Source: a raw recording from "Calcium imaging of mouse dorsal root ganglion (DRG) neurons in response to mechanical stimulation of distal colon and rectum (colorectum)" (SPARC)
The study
The authors image whole DRGs ex vivo, still connected to the colorectum, to characterise how colorectal sensory neurons respond to mechanical and chemical stimuli and where in the ganglia they lie.

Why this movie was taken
It is one of many recordings across ganglia, mice and stimuli, not chosen for what it shows, and may be uneventful. L2 ganglion, male mouse, 22.8 weeks, zymosan group (not explained in the record). VGLUT2 sensory neurons express the calcium sensor GCaMP6f (brighter when calcium rises); widefield. The file name gives the stimulus as mucosal shear (fluid flow along the colorectal lining); onset times are not recorded. Only a small share of a ganglion's neurons serve the colon. Top panel: fluorescence as deposited, reduced in size. Bottom panel: same field, aligned, each spot's rise over its baseline relative to its surroundings (black none, white 4%), lightly smoothed in space and time. It hides field-wide changes; focus shifts, movement or debris can light it up, and rings or crescents during shifts are probably dust. 175 frames, 0 to 34.8 s, one in 12 kept, so brief events can be missed. Scale not recorded; the record's frame rate does not fit this file.

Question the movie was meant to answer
Do any neurons in this ganglion change their calcium signal during the recording, and if so which, when and how?

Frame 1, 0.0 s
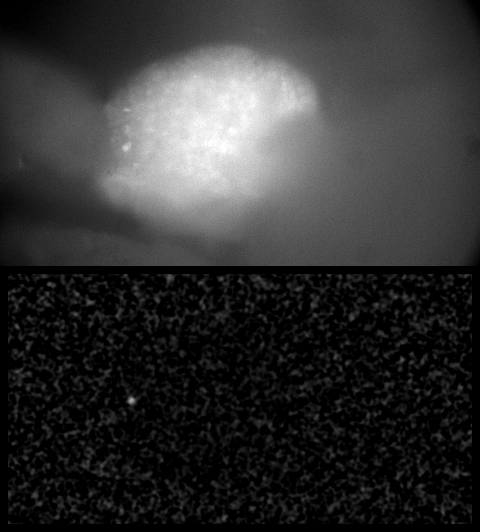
This is a whole L2 dorsal root ganglion, a packed cluster of sensory neuron cell bodies, each with one axon that splits toward a peripheral target and the spinal cord. The VGLUT2 neurons carrying GCaMP6f fill the bright dome; the dim bands beside it are probably nerve or root and surrounding tissue. When flow shears the colorectal lining, mechanosensitive endings should depolarise and fire. Spikes that travel up the axon and invade the soma open voltage-gated calcium channels, and calcium binding brightens GCaMP6f. It then fades over roughly a second or more as pumps and buffers clear the calcium. L2 neurons serve many other tissues, so only a few cells, if any, should answer, and the zymosan group may have altered sensitivity if zymosan was used, as elsewhere, to inflame the gut.

At the start the ganglion is largely quiet: most somata merge into a steady glow, which reports resting GCaMP6f and out-of-focus light rather than firing. One soma-sized spot near the ganglion's edge, close to a few unusually bright cells, already stands above its own baseline. It may be a neuron with raised calcium, either spontaneously active or already stimulated, but a single frame cannot exclude a small shift of a bright cell.

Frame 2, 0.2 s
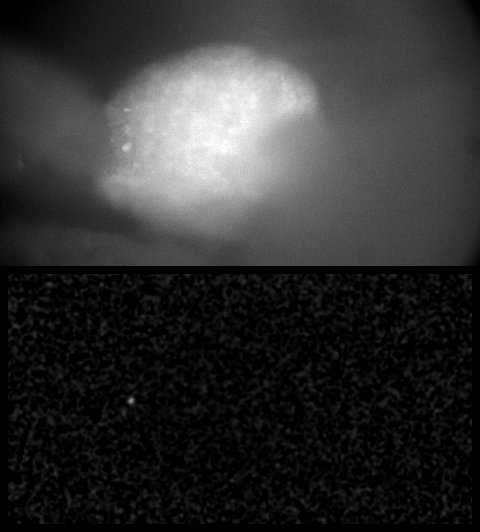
The same single neuron still holds its calcium above baseline, and no other cell has clearly joined it. Its signal stays soma-sized and in the same place next to the brightest cell at the ganglion's edge, only slightly weaker than before. That persistence argues against random noise, and fits a soma whose calcium is slowly being pumped out and buffered after spikes fired before the recording began. With GCaMP6f, 0.2 s is too short for much decay, so the small drop cannot yet separate a fading transient from steady activity. A faint patch beside it is too weak to count as a second neuron.

The rest of the ganglion shows no local rise; the weaker speckle is a change in noise, not falling calcium. With the flow's onset unknown, this cell's activity could be spontaneous or evoked, and a slight displacement of its bright neighbour remains possible.

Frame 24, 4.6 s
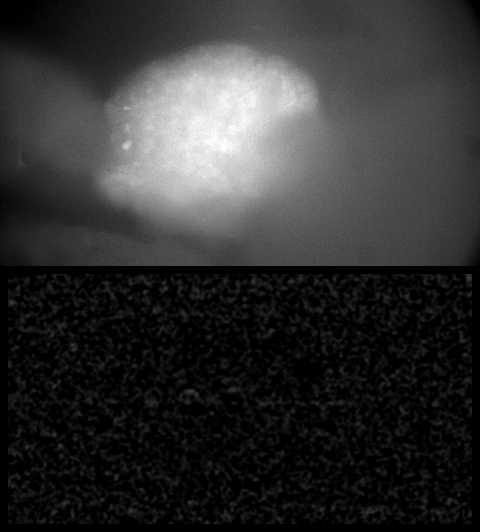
One neuron near the ganglion's edge is active in separate brief episodes. Its calcium signal falls close to the background within about a second and is gone by 1.6 s. It is raised again in the same soma-sized spot at 2.4 s, and is gone by 3.2 s and still absent now. Most likely one or a few spikes invaded the soma each time and let calcium in, and pumps and buffers then cleared it. This rules out the steady activity I left open earlier. Between the sampled frames, other transients could have been missed.

No other neuron joins in, so there is no sign of a population response to flow. The cell may be spontaneously active or may serve another tissue; two episodes cannot link it to shear. The whole ganglion has now shifted slightly, so the faint crescent inside it is probably dust, not a new responder. That shift does not relight the active spot, which weakens the displacement explanation.

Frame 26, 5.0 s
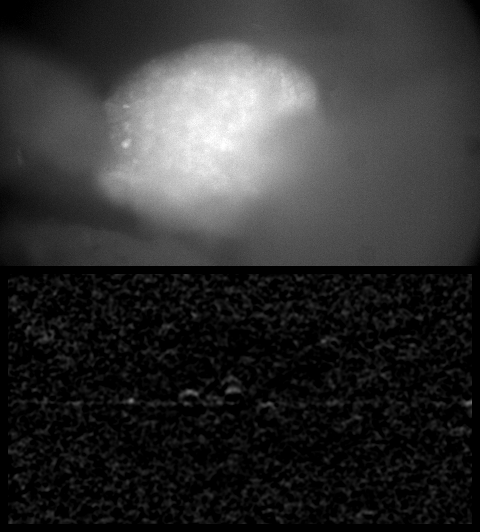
The edge neuron fires a third time just after the ganglion is pulled aside. Its soma-sized spot beside the brightest edge cell is absent at 4.8 s and bright at 5.0 s, a rise of about 4% over its surroundings within 0.2 s. The ganglion's jump, a bit over a third of the width of the brightest cell, is already complete by 4.8 s, so the brightening comes afterwards. It also has the shape of this neuron's other rises. A faint line crossing the whole field, probably a camera seam exposed by alignment, runs under the spot, but it appears with the jump rather than with the later brightening. A few spikes invading the soma and opening calcium channels is therefore the better reading.

The bright somata and the dome's outline move together, and somatic texture softens slightly, suggesting a small change in focus too. The crescents strengthen and a second becomes clear, but a transient should fill a soma rather than outline one side, so dust remains the better reading for them. The ganglion is still tethered to the gut, so fluid flow or a muscle contraction could be tugging on it, and the tug might even have excited this cell. Both are guesses, and the jump is not a marker of stimulus onset.

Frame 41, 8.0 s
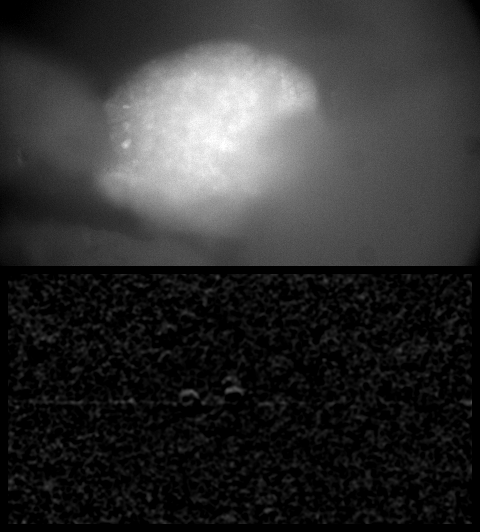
The edge neuron clears the calcium from its third episode, rests, and begins to fire again as this interval ends. Its spot beside the brightest edge cell is strongest about 5.0 to 5.4 s, weakens by 5.6 s, is faint at 6.0 s and is lost in the background by about 6.4 s. That is an exponential-like decline over a second or so, as in its earlier episodes, which fits calcium being pumped out and buffered after a few spikes. The seam beneath it and the crescents persist while the spot fades, so neither is its source. At 8.0 s the same soma brightens again after more than a second of quiet; the rise is still small, but clearly above flicker.

The ganglion holds its shifted position until about 7.4 s and has barely started to return by 8.0 s. The crescents keep their one-sided shape, as fixed dust would against a displaced ganglion. Visible episodes in this cell start about 3 s apart so far, near 2, 5 and 8 s. No new neuron joins in, so if shear is already under way, it has recruited no visible group of L2 neurons.

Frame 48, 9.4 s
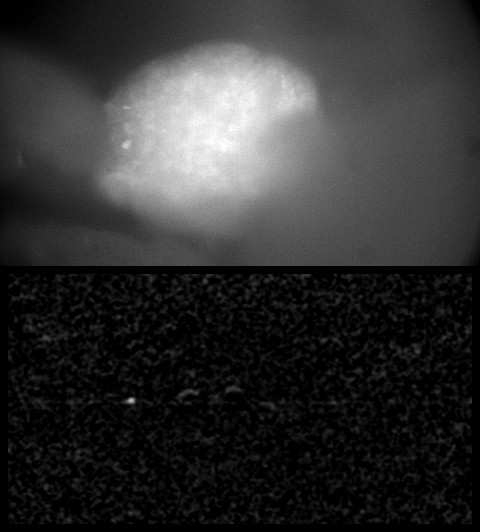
The edge neuron now fires twice in close succession. Its soma-sized spot beside the brightest cell brightens at 8.2 s, holds at 8.4 s and has fallen only to about half by 9.0 s. Between 9.2 and 9.4 s it then jumps by more than 4%, to its strongest level so far in this interval. Calcium probably enters with one or a few spikes each time, and here the second entry arrives before pumps and buffers have finished with the first, so part of the higher level is leftover calcium. The seam and crescents fade slightly as the spot peaks, so neither explains it well.

A second, much weaker rise of about 1% begins deep inside the dome at 8.8 s and is still there at 9.4 s. It is soma-sized and blurred, and may be another neuron letting in a little calcium. It lies close to a crescent while the ganglion is creeping back, however, so it stays doubtful unless the same spot is active again.

Irregular bursts in one cell, present from the first frame, suggest ongoing activity more than a shear response, but the unknown flow timing leaves this open.

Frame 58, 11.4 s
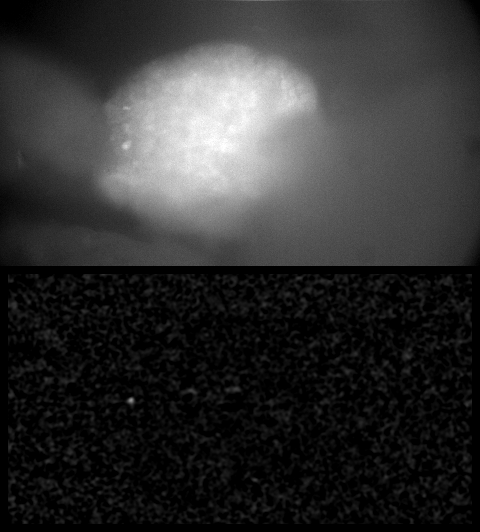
The edge neuron fires again before it has cleared its last calcium load, so its loads add up. Its signal declines from 9.4 to 9.6 s to about two fifths by 10.4 s, jumps by 10.6 to 10.8 s to its strongest level yet, and has dropped markedly by 11.4 s. A rise within about 0.2 s and a fall with a time constant near 1 s are what spike-driven calcium entry followed by buffering and pumping should produce. The jump at 10.6 s is about as large as the one at 9.4 s, roughly 4.5% each. The higher peak therefore needs only leftover calcium, not a bigger group of spikes.

The ganglion creeps back and the crescents and seam weaken while this soma brightens, so movement is a poor explanation for its signal.

Rises now start about 1.2 s apart, at 8.2, 9.4 and 10.6 s, against about 3 s earlier, so the cell is firing more often for the moment. Increasing drive from shear could do this, but so could irregular spontaneous bursting. The faint rise deep in the dome lasts until about 10 s and then disappears; it is still too weak and too near the crescents to count firmly as a second neuron.

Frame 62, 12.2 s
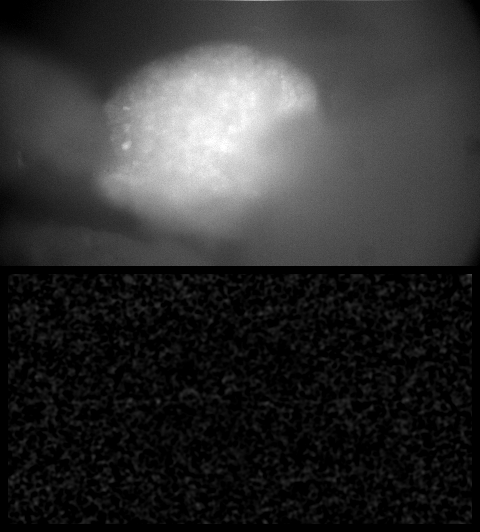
The edge neuron stops firing and nearly clears its latest calcium load. Its soma-sized signal shrinks from 11.4 s, is only a faint speck by 12.0 s and barely stands out from the background by 12.2 s, at about a fifth of its peak, with no new jump on the way. The fall since 10.8 s is roughly exponential with a time constant of about 1 s, close to the earlier episodes. That repeatable fall is what one cell's pumps and buffers should produce once spikes stop invading the soma, with the sensor's own unbinding adding to it. A faint crescent persists after the spot has gone, again separating this signal from the leftover shift.

The last rise began about 1.6 s ago, already longer than the recent 1.2 s gaps, so the faster firing seen at 11.4 s is not holding steady. No other neuron shows a rise above flicker, so there is still no sign that shear has recruited a group of cells.

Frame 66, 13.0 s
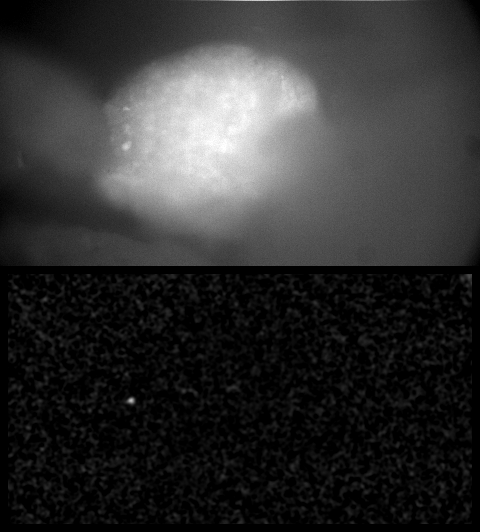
The edge neuron fires again almost as soon as it has recovered, loading its soma with fresh calcium. Its spot is just emerging at 12.4 s, jumps to near its peak by 12.6 s, stays high at 12.8 s and is weaker at 13.0 s. Almost all of the rise, about 5% over its surroundings, falls within 0.2 s, which fits calcium channels opened by a spike or a short group of spikes. The decline that follows shows entry has stopped and clearance has started.

Since 8 s, its rises have started 1.2, 1.2 and now 2.0 s apart. This weakens the idea of steadily increasing drive that I raised at 11.4 s, and fits irregular bursting, which could still be spontaneous or sustained by flow.

The crescent keeps fading as the soma brightens, so movement again explains little. No second neuron rises above flicker here.

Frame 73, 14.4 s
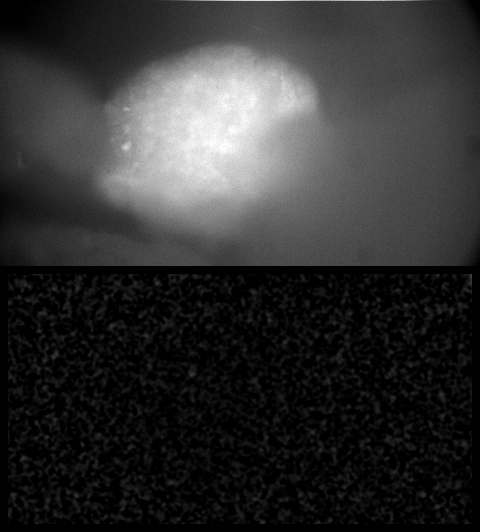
The edge neuron has stopped firing for now and is clearing its calcium. Its signal falls through 13.2 and 13.4 s, is still at about half its peak at 13.6 s, has shrunk to a faint speck by 14.0 s and is close to the background by 14.4 s, with no fresh jump. The time constant, about 1.1 s, is similar to its earlier episodes, so calcium removal seems to work at one pace and what varies is when the next spikes arrive. By 14.4 s, about 1.8 s after its last rise began, this is a pause within its usual gaps rather than evidence that any drive has ended.

A faint patch deep inside the dome, well away from this cell, appears at 14.2 s and remains at 14.4 s at about 1.5%. It lies at the same spot as the doubtful rise at 8.8 to 10 s and has the size of a soma. The ganglion is now nearly back in place and the crescents have gone, so a second neuron letting in a little calcium is the likelier reading.

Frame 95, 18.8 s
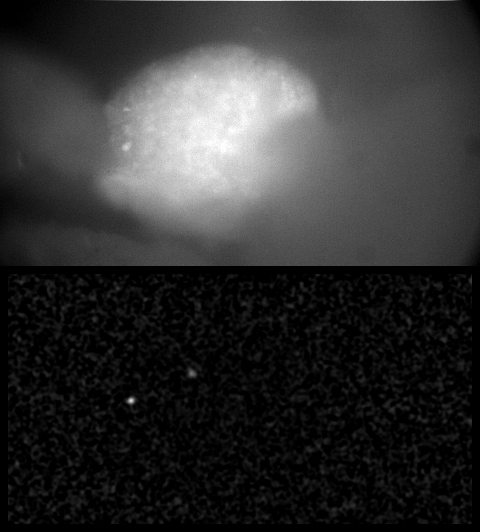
A second neuron, deep inside the dome, is now clearly firing. After the faint step at 14.2 s its soma-sized signal jumps between 14.6 and 15.2 s to about 3.5%, is weaker at 15.8 s, faint at 16.6 s and almost gone by 17.4 s, then climbs again from 18.2 s and is raised at 18.8 s. The ganglion holds still and no crescents appear, so calcium entries driven by spikes, each followed by clearance, are the best reading. The fall has a time constant of about 1.4 s, somewhat slower than the edge neuron's 1.0 to 1.2 s, as larger loads, stronger buffering or light from out of focus could cause.

The edge neuron shows no rise from 12.6 s until 17.8 s, its longest pause so far. It then brightens in two steps, at 17.8 and 18.4 s, peaks at 18.6 s and has begun to fall at 18.8 s, so a second group of spikes probably arrived before the first load was cleared.

The deep cell fires near 15 s while the edge cell is silent, which argues against one tightly shared drive; their overlap near 18.8 s may be chance. The deep cell could be answering shear, but its separate episodes also fit spontaneous firing.

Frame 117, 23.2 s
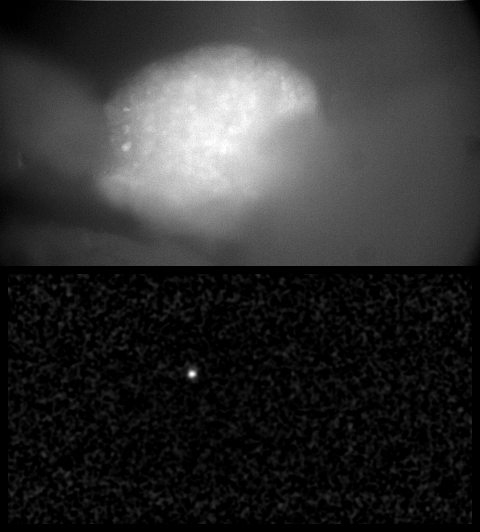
The deep neuron moves from separate episodes to a stepwise calcium build-up. Its signal crests at 19.0 to 19.2 s and falls to under half by 20.2 s. It then climbs in three steps, near 21.0, 21.6 and 22.2 to 22.4 s, with brief plateaus between, and holds its highest level yet from about 22.4 to 23.2 s. A single group of spikes would have faded within a couple of seconds. The cell is therefore probably firing repeatedly, each calcium load adding to what pumps and buffers have not yet removed, and the final plateau suggests entry and removal nearly in balance. Focus drift is unlikely to climb in steps in one soma while the bright edge cells stay unlit.

The edge neuron does the reverse: its signal decays smoothly from 18.6 s, is faint by 19.6 s, reaches the background by about 20.8 s and shows no rise after that. This supports separate drives to the two cells, with their overlap near 18.8 s a coincidence. The climb makes a continuing stimulus such as shear more plausible for the deep cell than I suggested at 18.8 s, but spontaneous bursting remains possible. No third neuron joins in; a pinpoint flash at 19.2 s lies outside the ganglion and is a camera event, not a cell.

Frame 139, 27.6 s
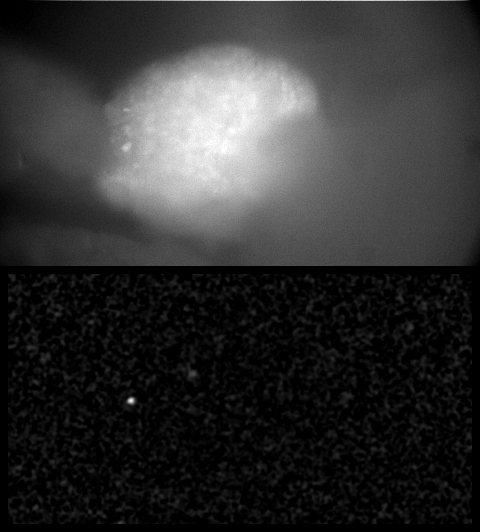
The deep neuron has stopped building up calcium and is clearing it slowly. Its signal leaves its plateau after 23.4 s, falls to about two fifths by 24.6 s, and lingers as a faint remnant at 25.4 and even 26.2 s. The time constant is about 1.7 s, against about 1.4 s after its earlier episodes, as expected if repeated spikes left a larger load for its pumps, mitochondria and buffers, though a few late spikes could also prolong it. A smaller rise at 26.6 to 26.8 s rides on that remnant and is already fading by 27.6 s, so it probably marks a short new group of spikes. The build-up seen at 23.2 s was therefore brief, which weakens the case for continuous drive from shear.

The edge neuron, with no rise since 18.4 s, is dark at 26.8 s, then climbs in steps from 27.0 s and is strongly raised and still rising at 27.6 s, while the deep cell is declining. Each step, about 3% within 0.2 s, probably marks one or a few further spikes arriving before the previous calcium has gone. Their mismatched timing still favours separate drives, spontaneous or from different endings. No convincing third neuron joins in.

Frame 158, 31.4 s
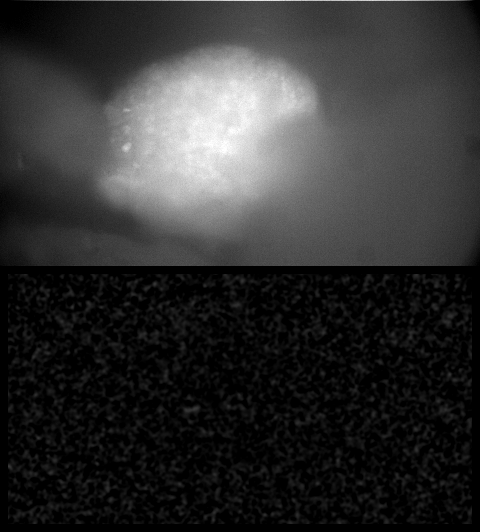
Both active neurons fall silent, and by 31 s the ganglion looks almost as quiet as at its calmest earlier moments. The edge neuron first finishes the largest rise of the recording. It climbs a last step at 27.8 s, peaks at 28.0 s at about 9% over its surroundings, has fallen by about half at 28.8 s, is faint by 29.6 s and returns to its baseline only near 31 s. It was dark at 26.8 s, so no calcium was left from earlier episodes; the stepwise climb points to several spikes in about a second, each adding to the last. Once entry stops, the load falls with a time constant of about 1.1 s, much as before. The pumps and buffers thus keep the same pace after a big burst, and the load simply takes longer to disappear because it started higher.

The deep neuron fades more slowly: a residue below 1% lingers in its soma until about 31 s, with no clear new rise. Shared silence could mean flow has ended, but both cells have paused before.

A faint, flattened patch elsewhere in the dome at 29.6 s is again visible at 31.4 s. It barely exceeds flicker and could be dust or the seam, so it is not yet a third neuron.

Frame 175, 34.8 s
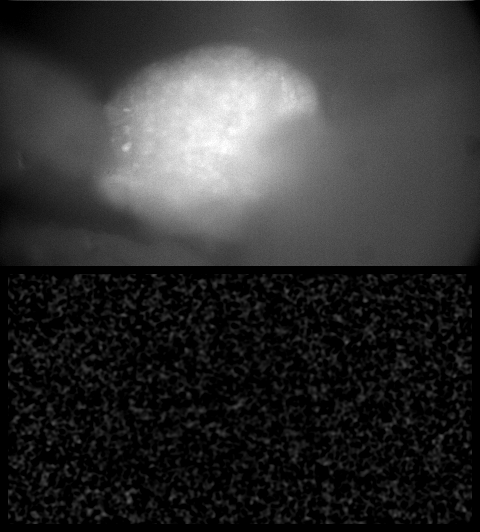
The edge neuron fires again after its pause. Its soma is dark at 32.0 s, rises from 32.4 s to a first peak at 32.6 s, falls to about half by 33.0 s, then jumps again by 33.4 s and stays high to about 33.8 s, its highest level of this interval. Spikes probably let in a second, somewhat larger calcium load before the first had cleared. Pumps and buffers then bring it down by 34.2 s at the usual pace, but when the recording ends at 34.8 s about a third of the rise is still left, hard to see because speckle is stronger in that last frame.

The deep neuron stays silent, so the shared quiet at 31.4 s was probably a coincidence and is poor evidence that flow had ended. The flattened patch does not persist, so I would not count it as a third neuron.

Overall, two neurons change convincingly: one bursts irregularly from start to finish, with a pause of more than 8 s between the onset at 17.8 to 18.4 s and the next at 27.0 s. The other is clearly active from about 14 to 28 s. The first looks spontaneous or continuously driven; the second could be answering shear, but without the flow timing neither can be assigned to the colon.

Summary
Colorectal afferents have their cell bodies in ganglia like this one. When shear depolarises their endings, spikes that invade the soma should let in calcium and brighten GCaMP6f. Here most of the L2 ganglion kept a steady resting glow, and only two neurons changed convincingly. The edge neuron was already raised at 0.0 s and fired in irregular episodes: from about 2, 5 and 8.2 s, then 9.4, 10.6 and 12.6 s, 17.8 to 18.6 s, 27.0 to 28.0 s and 32.4 to 33.4 s. Its rises took about 0.2 s per step and decayed with a time constant of about 0.8 to 1.3 s, large ones needing 2 to 3 s to disappear. The deep neuron may have risen faintly at 8.8 to 10 s. It stepped up at 14.2 s, peaked at 15.2 and 19.2 s, and climbed in steps from 21.0 to a plateau at 22.4 to 23.4 s. It rose briefly again at 26.8 s and faded until about 31 s. The ganglion also jumped aside at 4.6 to 4.8 s and crept most of the way back by about 14 s, producing crescents that were probably dust. All times depend on an uncertain frame rate: at the 100 frames per second of a similar published preparation (PMC6513768), every interval would be about 0.6 times as long.

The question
Yes, two neurons change their calcium signal: one bursts irregularly throughout, the other mainly from about 14 to 28 s. The movie answers which, when and how fairly clearly, but not why, so overall the answer is partial. The edge neuron is shown at 0.0, 5.0, 9.4, 10.8, 12.8, 18.6, 28.0 and 33.6 s, and its silence at 22 to 26 s. The deep neuron is shown at 15.2, 19.2 and 23.2 s. The crescents at 8.0 s and a one-frame flash outside the ganglion at 19.2 s should not be counted as responders. Without flow onset, neither cell can be assigned to shear or to the colon. Activity at the same two soma positions in two recordings from this ganglion labelled as distension makes a shear-specific response less likely. Widefield glow, small signals and skipped frames could hide further cells.

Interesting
1. The edge neuron is active from the first frame, and a spot at its position also bursts in both of those distension recordings. It may fire spontaneously, perhaps through sensitisation or axon injury. Purely mucosal colorectal afferents are described as silent at rest and insensitive to distension, and those responding to both stimuli as absent from the splanchnic supply, which has its cell bodies in thoracolumbar ganglia (PMC6288476); these rules may not hold after zymosan. I am confident of the repeated rises, but not their cause. Recording before flow, then blocking conduction between gut and ganglion, would separate the possibilities; such a block silenced spontaneous firing in inflamed mice (PMC11017743).

2. Both neurons add calcium in steps: the deep one at 21 to 22.4 s, the edge one at 27.0 to 27.8 s. In a similar preparation single spikes usually gave rises above 3% and summed when they came faster than one every 2 s (PMC6513768), so each step may be one or a few spikes. The deep cell then clears with a time constant of about 1.7 s, against 1.4 s after its smaller episodes, through a larger load, slowed clearance or late spikes. I am fairly sure of the steps and less sure of the slower tail. Simultaneous soma recording, or stimulating its axon with known spike numbers, would test both.

3. The edge neuron fires within about 0.4 s of the ganglion's jump, and its closest-spaced episodes at 8 to 13 s fall during the slow return. Contraction or flow might tug the tissue and excite the cell. I hold this weakly, because it fires before the jump and its largest burst comes when the ganglion is still. Tracking gut movement, gently displacing the ganglion without flow, and relaxing the muscle would test it.

